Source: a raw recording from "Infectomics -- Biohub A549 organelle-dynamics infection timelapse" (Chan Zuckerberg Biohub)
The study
Live A549 human lung adenocarcinoma cells carrying fluorescent reporters are imaged over time by correlative label-free and light-sheet microscopy (Mantis). With this marker, the archive holds 45 fields with dengue virus at MOI 5 and 9 uninfected fields.

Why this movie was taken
It is one dengue field (MOI 5) of a collection made to follow organelles and reporters during infection; it was not chosen for what it shows and may be uneventful. Left panel: fluorescence, green = G3BP1 (a cytosolic protein that can gather in stress granules), magenta = pAL40, a viral infection reporter. From general knowledge, not the record, such sensors are anchored in the endoplasmic reticulum and move into the nucleus if the viral protease cuts them. Right panel: label-free phase, same field, one plane. 67 frames, 30 min apart, about 5 to 38 h after infection (archive's clock); 0.227 µm per pixel. Fluorescence is a projection that may miss part of the cell depth; gamma 0.7, fixed contrast, bright parts can saturate. Bleaching, drift and focus are uncorrected. Fields of one well may overlap.

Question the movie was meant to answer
Do the distributions of G3BP1 and the infection reporter, and the cells' appearance in phase, change over this period, and if so when and in which cells?

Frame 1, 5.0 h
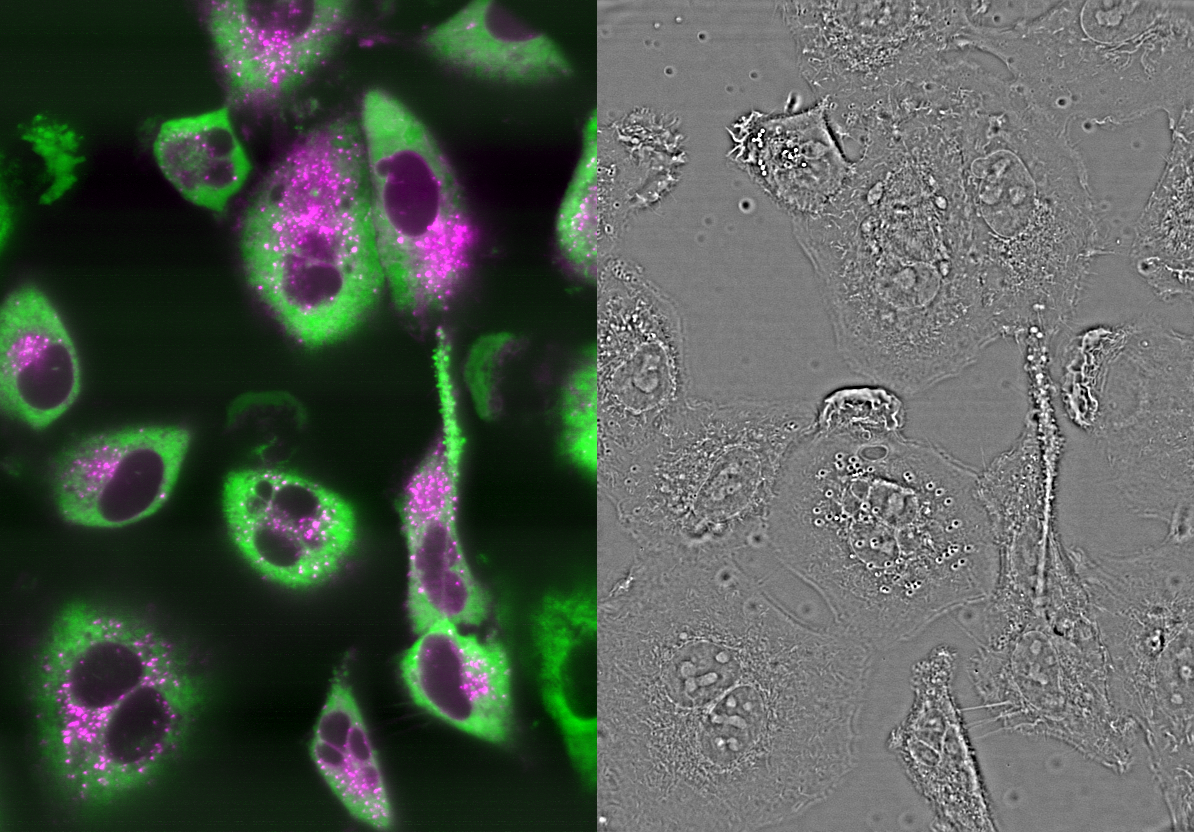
These A549 cells, a lung epithelial line, are being watched for two responses to dengue virus. The virus enters by endocytosis, and its RNA is translated at the ER into a polyprotein that is cut partly by the viral protease NS2B-NS3. If pAL40 works like similar sensors, that protease would free it to enter the nucleus. G3BP1 binds RNA in the cytosol; when translation initiation stalls, it condenses with untranslated mRNA into stress granules, a response that flaviviruses often suppress in other studies.

At 5 h neither response is evident. G3BP1 fills the cytoplasm smoothly and is excluded from nuclei, with no clear granules, so there is no sign of a widespread stress response. The infection reporter is concentrated beside the nuclei, mostly in puncta rather than an ER-like network; these may be reporter clusters or material in lysosomes. Nuclei hold only faint signal, some of which could be out-of-focus light, so this is the baseline for later nuclear entry.

Most cells are spread and attached, with clear nucleoli. Several have paired or lobed nuclei, and one is filled with round, refractile vesicles or droplets. Ruffled edges and a thick, G3BP1-containing process show active, varied cell margins. Infection cannot yet be assigned to any cell.

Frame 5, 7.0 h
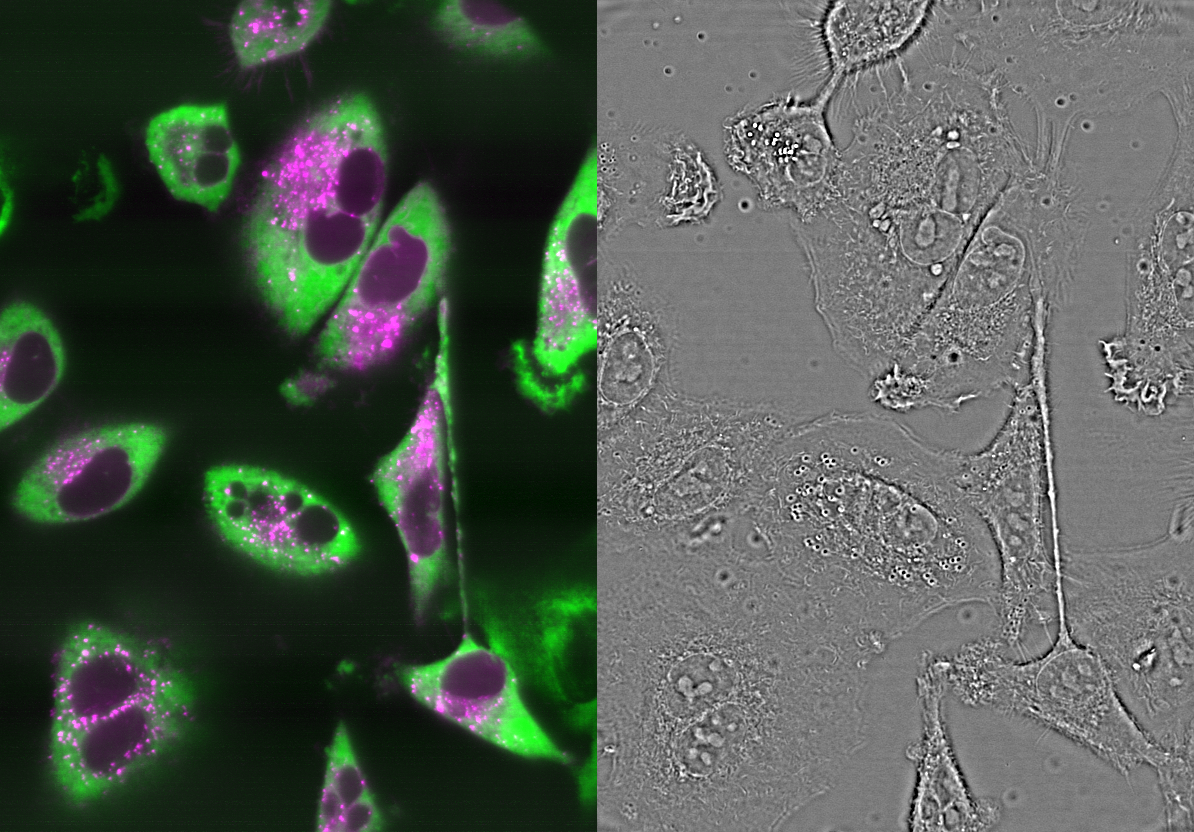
The cells are mostly crawling and reshaping over these two hours, with at most a first trace of a response to virus. In the upper pair, the single-nucleus cell slides along its binucleate neighbour, ending with a narrow gap between them and a small ruffled protrusion at its lower end. Its reporter puncta shift to that side of the nucleus, while the neighbour's nuclei move toward the shared border, so the puncta and nuclei are probably carried by cytoskeletal reorganization.

The thick process now clearly arises from the cell below the spindle-shaped one. It thins into a long tether as the two bodies separate; it could be a stretched tail or an anchored leading process. Between 6.5 and 7 h the uppermost cell abruptly contracts, leaving fine retraction fibres and a strand to its neighbour; this may be detachment of its edges or early mitotic rounding. The small compact cell beneath it blebs all round at 6 h and is smooth again at 6.5 h, a reversible burst of cortical contraction.

G3BP1 remains diffuse, its brighter rims fitting thick ruffles rather than granules. Nuclear reporter drifts up faintly in the lower binucleate cell and the single-nucleus cell, to less than twice the 5 h level, while the cell at the left stays flat; this could be the first release but is too small to call. The vesicle-filled cell keeps its vesicles, which were already there at 5 h.

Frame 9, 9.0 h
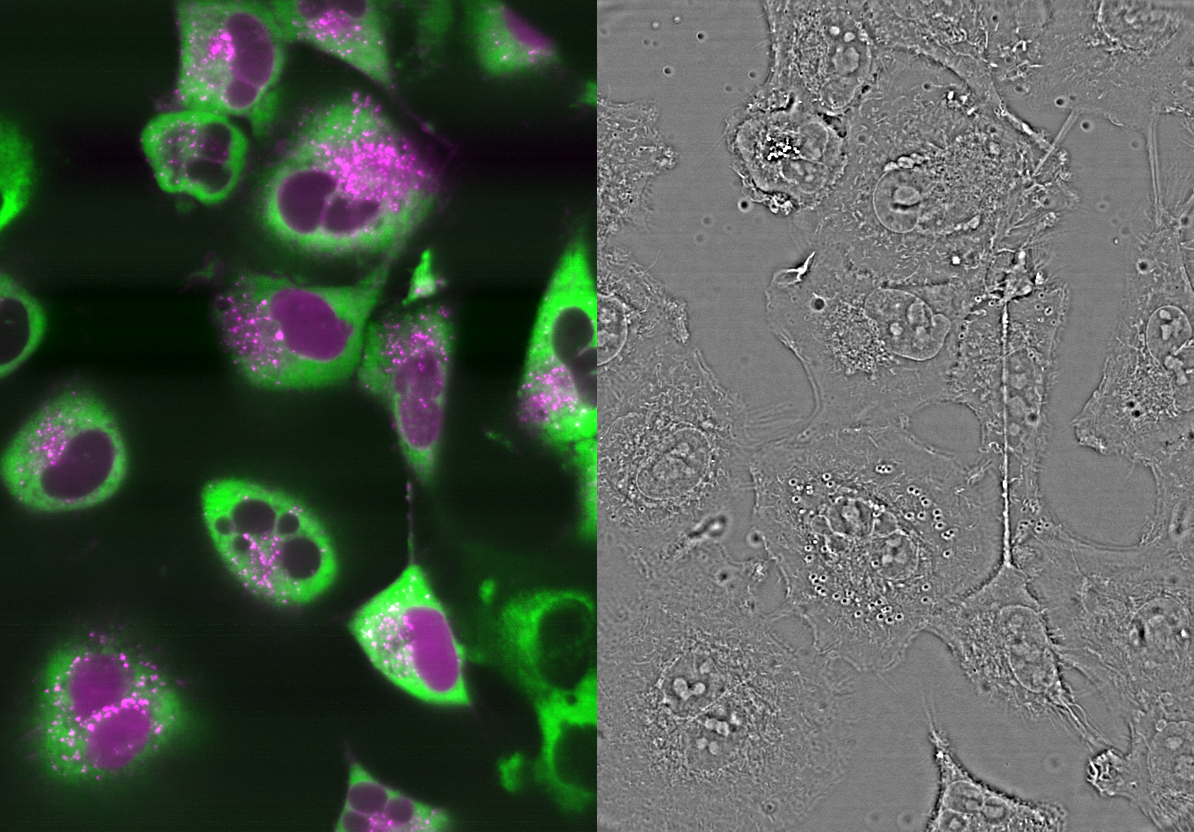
The first cells are now probably processing the reporter: nuclear pAL40 signal, barely up at 7 h, climbs gradually rather than in one step. In the lower binucleate cell it is about double its 5 h level by 7.5 h and four to five times by 9 h; in the tethered cell it about triples by 9 h and is then the strongest; in the single-nucleus cell of the upper pair the rise is smaller, and in the spindle cell weaker still. The tethered cell also becomes more compact, which could add brightness, but the binucleate cell stays spread and in place, so shape alone is a poor explanation. Nuclei of the vesicle-filled and upper binucleate cells stay dim, arguing against a field-wide imaging change. This fits NS2B-NS3 cleavage starting at different times in different cells, though cleavage itself is not seen; a similar ER-anchored reporter begins entering nuclei at about 8 h of dengue infection (PMC9640912).

G3BP1 remains diffuse. Bright dots in the tethered cell look like reporter puncta over dense cytosol rather than clear stress granules.

The uppermost cell respreads by 7.5 h without a visible division, so its contraction was probably transient detachment. Meanwhile, the upper pair separates and the single-nucleus cell turns toward the spindle cell.

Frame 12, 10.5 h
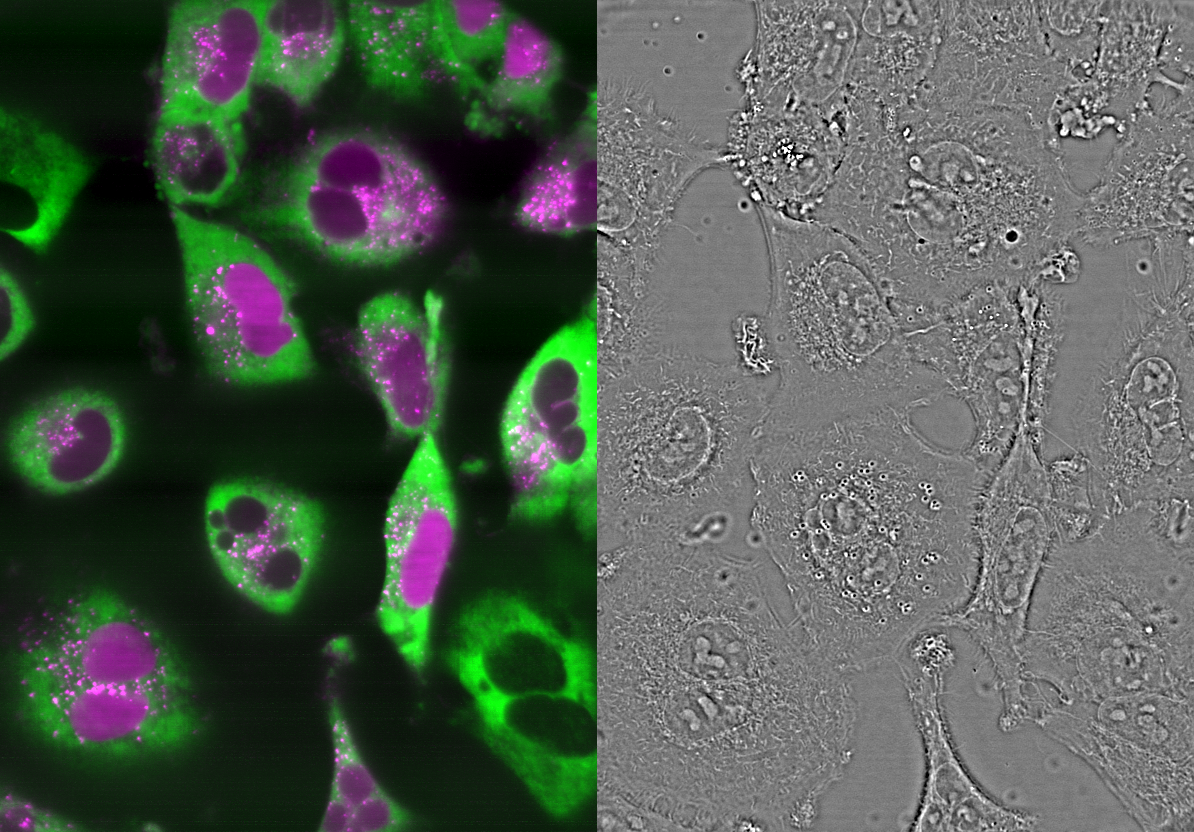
Nuclear reporter keeps accumulating in the same cells, which supports progressive NS2B-NS3 cleavage rather than a passing shape effect. It climbs steadily in the single-nucleus and lower binucleate cells and stays strongest in the tethered cell, while the spindle cell remains intermediate. The uppermost cell now brightens too. The upper binucleate cell's nuclei rise only slightly as its puncta become less densely packed; that could be early release or just a change in cell thickness. Nuclei of the vesicle-filled cell stay dark, so the cells remain out of step.

The tethered cell moves along its tether, drawing into a spindle until it meets the spindle cell by 10 h. The tether thus acts as an anchored leading process. A cell below extends a similar process with a ruffled tip.

G3BP1 stays diffuse, with no clear stress granules. The small compact cell beneath the uppermost one, smooth at 9 h, is blebbing again from 9.5 h. Because it has already gone through several such bouts and recovered each time, this looks like recurrent cortical contraction rather than new damage.

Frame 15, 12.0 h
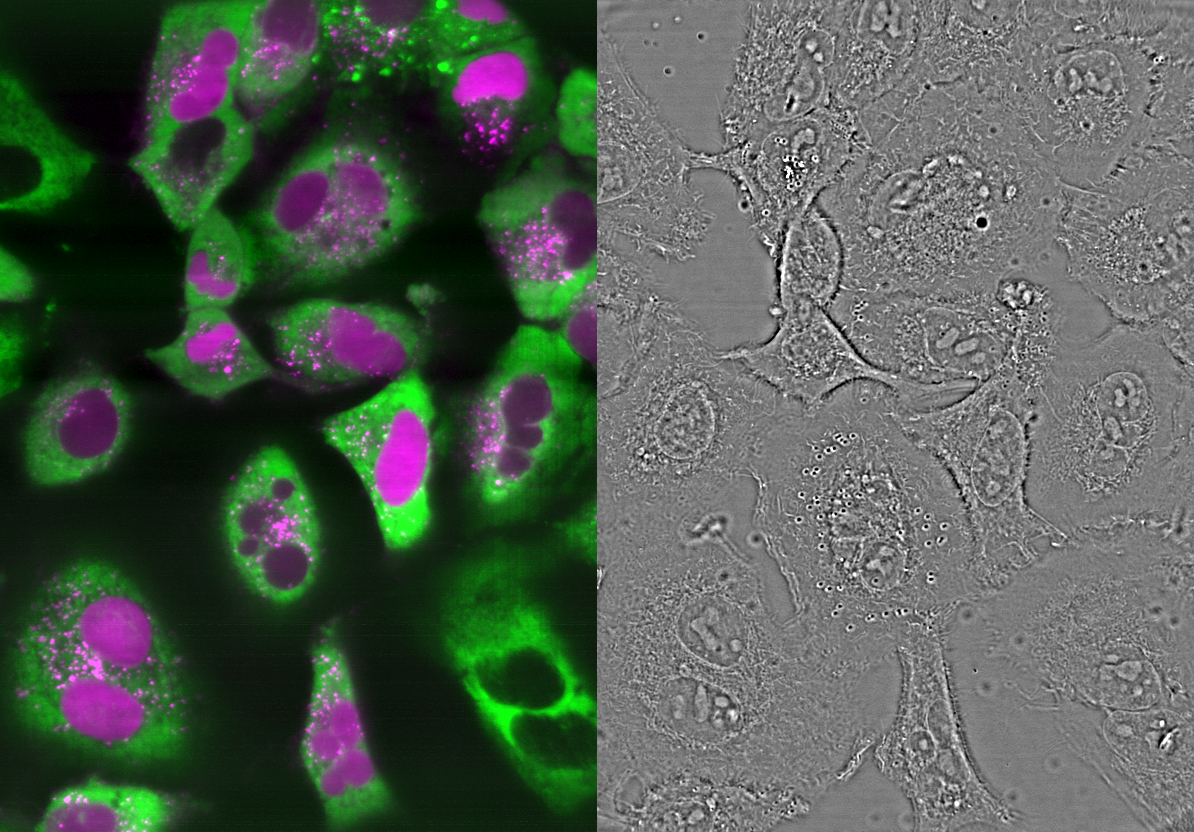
The single-nucleus cell, already rich in nuclear reporter, divides, so probable protease activity has not blocked mitosis. It is still flat at 11 h; by 11.5 h it has rounded on retraction fibres with a metaphase-like plate. Nuclear envelope breakdown has let the reporter mix with G3BP1 through the cytoplasm, leaving the chromosomes as a dim band. By 12 h two daughters are respreading, their small nuclei already concentrating reporter again. Such rapid recovery fits import of a soluble, released fragment, though some may associate with chromatin.

The first candidate stress granules appear in one cell near the top: G3BP1 foci, largely distinct from reporter puncta, emerge at 11 h and enlarge by 12 h as its cytosol looks depleted. What triggers them is unknown, and its nucleus is too unclear to score. G3BP1 alone does not identify the granule type: in A549 cells sensing double-stranded RNA, it also gathers in smaller, rounder bodies formed when RNase L destroys mRNA (PMC10830107).

Nuclear reporter also climbs in the spindle cell and the bright-nucleus cell near the granule-bearing one. The tethered cell contracts, shedding a G3BP1-containing fragment, then respreads. The compact cell smooths and spreads once more.

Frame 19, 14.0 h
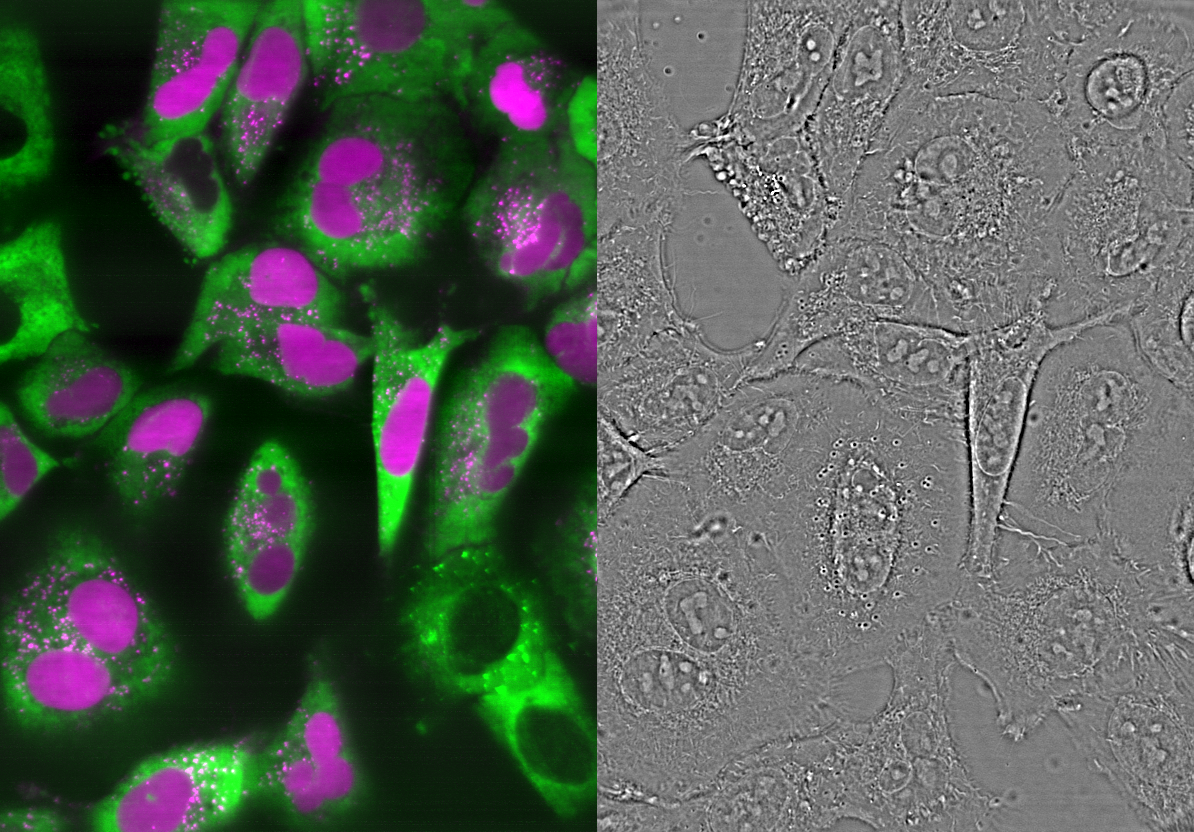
Two more steps of reporter release appear, again staggered from cell to cell: nuclear pAL40 climbs in the upper binucleate cell, mainly between 12.5 and 13.5 h, and in the cell beside the uppermost one. This late rise supports early release there rather than thickness alone. The vesicle-filled cell follows more weakly, its nuclei now brighter than the cytoplasm around them.

A second reporter-positive cell, beside the earlier daughters, divides: it rounds by 12.5 h with reporter mixed through its cytoplasm, splits into blebbing daughters by 13 h, and nuclei reimport reporter by 13.5 h. The earlier daughters separate; one settles against the spindle cell.

G3BP1 condensation seems reversible. Foci in the upper cell become fewer and larger, then dissolve by 14 h as diffuse G3BP1 returns, while new foci grow in a lower cell that shows almost no reporter anywhere, so its infection cannot be scored.

The compact cell blebs again with a dark nucleus. In the bright-nucleus cell, the reporter-filled body abruptly compacts and rounds by 14 h. Retained nuclear reporter argues against mitosis; a transient contraction or early death would both fit.

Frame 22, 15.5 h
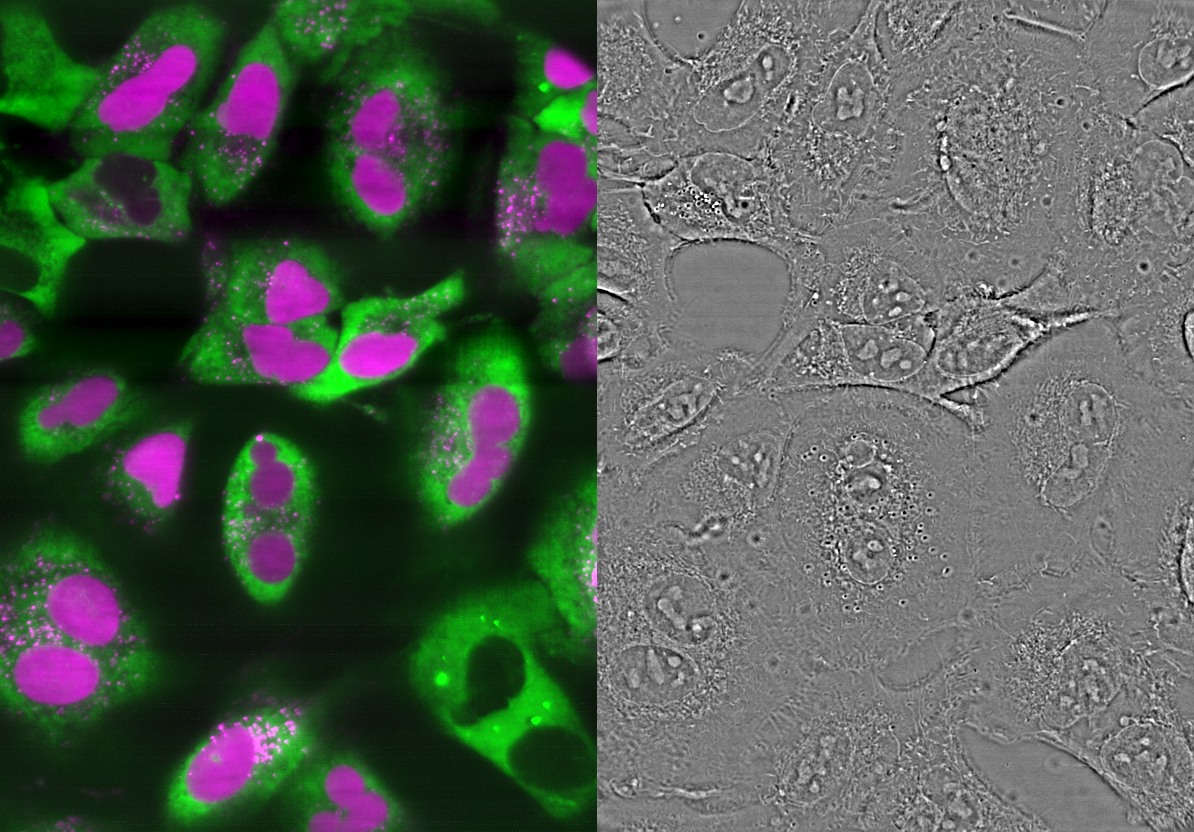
The infection response now splits further: reporter release advances in some cells, while stress-granule disassembly dominates in the reporter-dark lower cell. Nuclear pAL40 climbs in the spread cell with a lobed nucleus at the right and, modestly, in the vesicle-filled cell, consistent with late protease activity. One nucleus of the large rounded binucleate cell fades at 15 h but recovers by 15.5 h; with its body thickening, that is probably lost depth, not reporter export.

In the lower cell, many small G3BP1 foci give way by 15.5 h to a few larger ones as diffuse G3BP1 recovers. That fits dissolution with some fusion.

The bright spindle cell draws its body toward its forward end, thins its tail to a strand and loses it after 15 h, with its nucleus turning as tension is released. The compact cell stops blebbing by 14.5 h and spreads, its nucleus still dark.

The rounded bright-nucleus cell re-expands with its nuclear reporter intact, so its compaction was a transient contraction.

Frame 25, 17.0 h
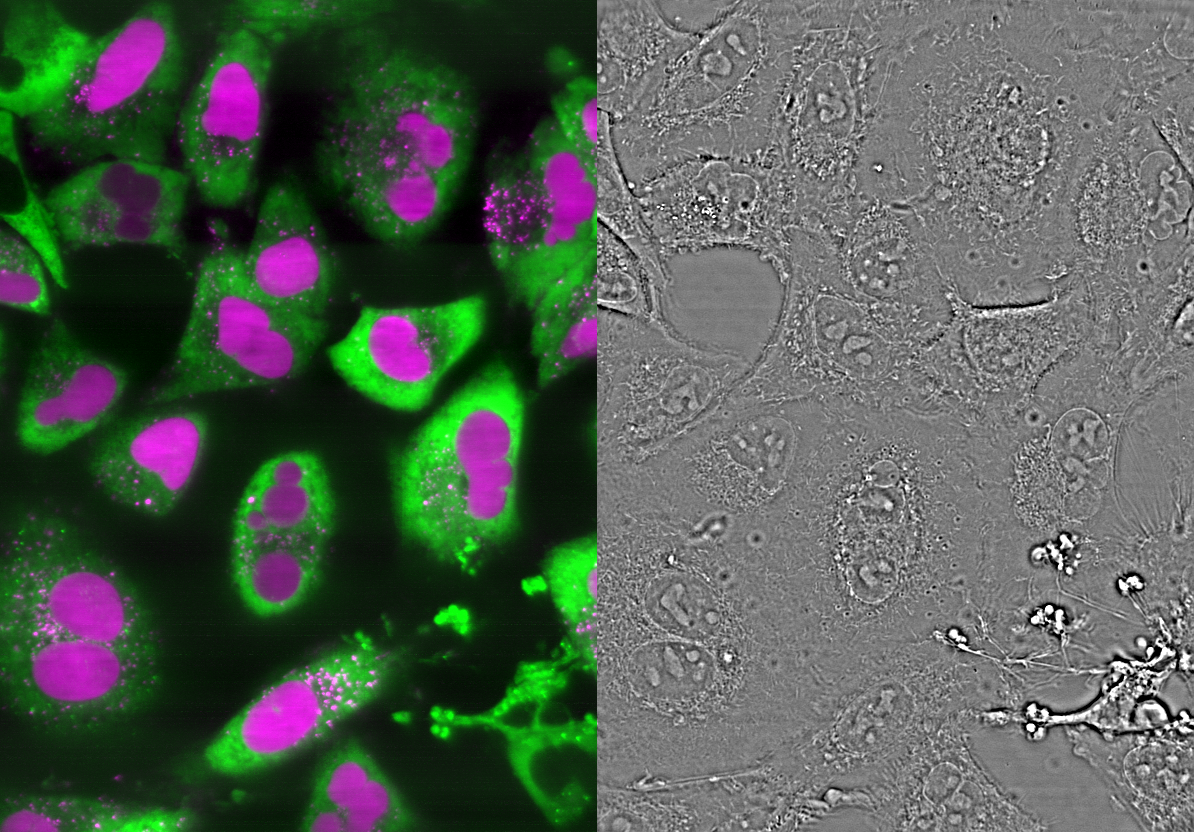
The reporter-dark lower cell that held the G3BP1 foci now dies abruptly. It is still spread at 16 h, with a few large foci left. By 16.5 h it has collapsed into refractile blebs, and by 17 h these lie along and at the ends of thin, beaded processes. This resembles apoptotic fragmentation, and G3BP1 retained in the blebs suggests their membranes have not yet ruptured. The adjacent dark nucleus and its cytoplasm remain, probably a separate surviving neighbour. The recovery of diffuse G3BP1 noted earlier therefore did not mean the cell would survive. Because this cell carries almost no reporter at all, whether infection caused its death cannot be told.

Meanwhile the formerly blebbing compact cell begins to gain nuclear reporter, rising modestly through 17 h, so it probably joins the late protease-active cells. A cell at the right margin with reporter signal shows small G3BP1 foci at 16–16.5 h that are largely gone by 17 h, possibly transient stress granules. The bright spindle cell spreads into a polygon and separates from the closely apposed pair beside it, an earlier daughter and the first spindle cell.

